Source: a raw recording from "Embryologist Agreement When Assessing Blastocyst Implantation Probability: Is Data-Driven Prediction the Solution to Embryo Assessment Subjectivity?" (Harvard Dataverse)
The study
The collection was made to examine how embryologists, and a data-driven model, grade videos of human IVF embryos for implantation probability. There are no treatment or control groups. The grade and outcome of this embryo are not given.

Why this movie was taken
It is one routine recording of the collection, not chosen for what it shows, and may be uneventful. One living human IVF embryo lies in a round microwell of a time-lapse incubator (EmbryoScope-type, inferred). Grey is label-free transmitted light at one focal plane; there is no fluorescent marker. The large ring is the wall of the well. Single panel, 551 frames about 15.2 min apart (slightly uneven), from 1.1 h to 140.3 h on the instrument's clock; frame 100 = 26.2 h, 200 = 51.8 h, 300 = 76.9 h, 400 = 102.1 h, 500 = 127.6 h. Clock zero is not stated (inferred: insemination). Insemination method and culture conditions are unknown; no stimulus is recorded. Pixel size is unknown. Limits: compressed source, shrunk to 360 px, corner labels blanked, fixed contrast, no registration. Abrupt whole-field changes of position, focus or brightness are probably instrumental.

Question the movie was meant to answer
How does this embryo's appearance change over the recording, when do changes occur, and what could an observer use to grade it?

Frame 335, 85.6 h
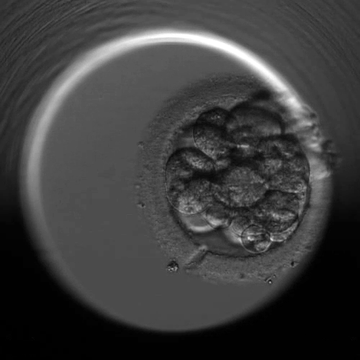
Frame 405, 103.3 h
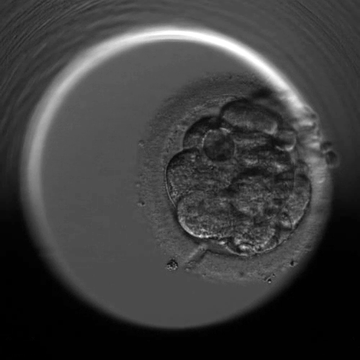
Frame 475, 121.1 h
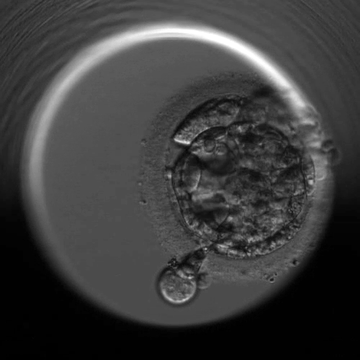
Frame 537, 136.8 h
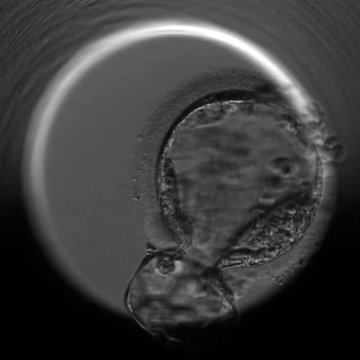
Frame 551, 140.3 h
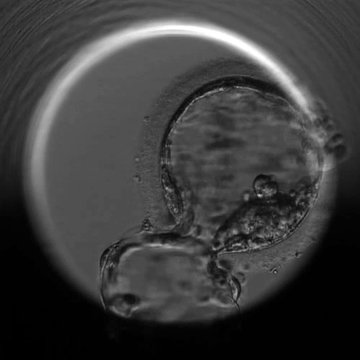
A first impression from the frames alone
Collapses come at shorter intervals, then move from the whole embryo to the sac once it herniates. Seen: whole-cavity losses fall near 112.5 h (minor), 120.5, 125.3 and 128.1 h, so the intervals shorten from about 8 to 5 to 3 h. After the sac emerges at about 132.5 h, no whole-embryo collapse is seen. Deflations occur in the sac instead, near 133.0, 135.0, 136.3 and 137.6 h, while the inner cavity stays wide. Inference: the hernia may act as a compliant pressure relief, so wall tension peaks and fails in the unsupported sac and not in the trophectoderm held by the zona. A junctional or contractile threshold reached sooner after each refill would explain the shortening. The sequence is short, and the last 2.7 h show no collapse, so a steady trend is not established.

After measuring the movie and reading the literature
Hatching embryo's outside bulge deflates, not the whole
One human embryo shrank as a whole several times inside its shell, and after part of it ballooned out through a hole, only the outside bulge was seen to deflate and refill, a pattern already counted in mouse embryos.

Two parts of the claim fail or remain open. The intervals between whole-embryo collapses do not shorten steadily, and the switch after herniation could not be repeated, because none of the three other movies has an inflated sac outside the zona.

The blastocyst lies inside a zona that gained a straight channel between 67.4 and 67.9 h, most likely by laser (inferred from the supplied frames). A plug of cells comes out from about 115.8 h; a fluid-filled sac inflates outside only from about 132.5 h.

Before that, the whole embryo collapses at 120.6, 125.4 and 128.2 h, losing about 25, 50 and 46% of projected area within one frame step. Distances between zona landmarks grow as the embryo fills and fall at collapse. They reveal an unlisted partial deflation at 118.3 h, so the gaps are about 2.3, 4.8 and 2.8 h. The event near 112.5 h is gradual.

After the sac forms, five deflations were measured, all in the sac, with the inner cavity still wide by eye: 133.0, 135.0, 136.3, 137.1 and 137.6 h. Two exceed 50% of sac area, one is 49% and two are 23%. No whole collapse was seen to 140.3 h. Zona landmarks show no mean recoil at these events (+0.11 px; SD of other steps 0.46), against falls of more than 1 px at three of four earlier events. The contrast is weak: the 128.2 h collapse moved them only 0.29 px, a two-landmark version gave -0.9 px at 135.0 h, and the zona had by then spread at its channel.

At 135.0 h the lost volume is too large to have moved inward unnoticed, so outward leak fits better. For the smaller events fluid exchange with the cavity is not excluded: one refill was nearly twice as fast as whole-embryo refilling. These volumes are hand-traced areas treated as spheres. One focal plane and 15 min sampling could hide brief cavity losses, but rim stability and the absence of repeated frames argue against an instrumental cause for the large events.

Pressure relief, lower inner tension and a junctional threshold were not tested. Only 7.5 h follow herniation, so coincidence remains possible.

The central pattern is already published. In mouse "8"-shaped hatching, outside collapse occurred in 64 of 74 embryos and inside collapse in none, against 4 of 9 unhatched; the authors say human recordings show outside collapse and give the same zona-resistance explanation (PMC5383253). The dataset record does not mention it; the source paper was not found. What is left is the sequence within one human embryo.

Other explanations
1. Coincidence or maturation: whole collapses would have ceased anyway. For: only about 7.5 h follow sac inflation, against earlier gaps of 2-5 h; chord rises before successive collapses shrink after 120.6 h. Against: sac deflations continue. About 0.15.
2. Sac contraction or reversible fluid exchange with the cavity. For: neck looks open; fast refill at 538-539 and +1.02 px chord at 531. Against: no chord rise of the expected size at the large 530 event. About 0.15 as the main cause; not excluded for the three smaller events.
3. Neck acts as a valve, isolating the cavity. For: no landmark recoil at sac events in the four-landmark mean. Against: lumen looks continuous from about frame 523; the recoil test is weak (0.29 px at the 503 collapse). Possible contributor, about 0.2; overlaps the main account.
4. Threshold reached sooner after each refill. Against: intervals do not shorten once 118.3 h is included. About 0.05.
5. Focus or instrument artefact: unlikely for the large events, given a steady rim and progressive refilling.

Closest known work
NEAREST: PMC5383253 (opened), mouse "8"-shaped hatching by time-lapse: outside collapse in 64/74 (86.5%), median 2; inside collapse in 0/74, against 4/9 unhatched. It says earlier human recordings show outside collapse too and explains it by water flowing to the unrestrained outside portion. Same: location, repetition, explanation. Differs: mouse, group comparison, 50% rule. Left as new: the order of events within one human embryo and zona-landmark traces, in the passages read.
PMC6334947 (opened): human thawed blastocysts, mean 2.0 contractions in the expanded group, more with fewer trophectoderm cells per area; no separate outside-sac collapse in the passages read.
PMC6993169 (opened): human spontaneous collapse; twelve blastocysts had two and one had three.
PMC10546075 (opened): meta-analysis, pooled incidence 37.0%; names assisted hatching as a source of variability.
PMC4682972 (opened): 8-shaped hatching and inner cell mass splitting in mouse; no outside collapse in the passages read.

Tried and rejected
Phase-correlation registration of the well (noisy; replaced by rim profiles). Radial kymographs for cavity area (inner edge too ambiguous for a number). First lower-right landmark lost after frame 519; redone with narrower search, then four in-period templates. The two-landmark recoil at 530 (-0.9 px) was not reproduced by the four-landmark mean, but is reported as contrary. The 436 chord drop was rejected because only one chord showed it. My earlier statement that sac refilling is no faster than whole-embryo refilling is withdrawn: it fails at 538-539. Searches for human outside-sac collapse gave no closer open paper.

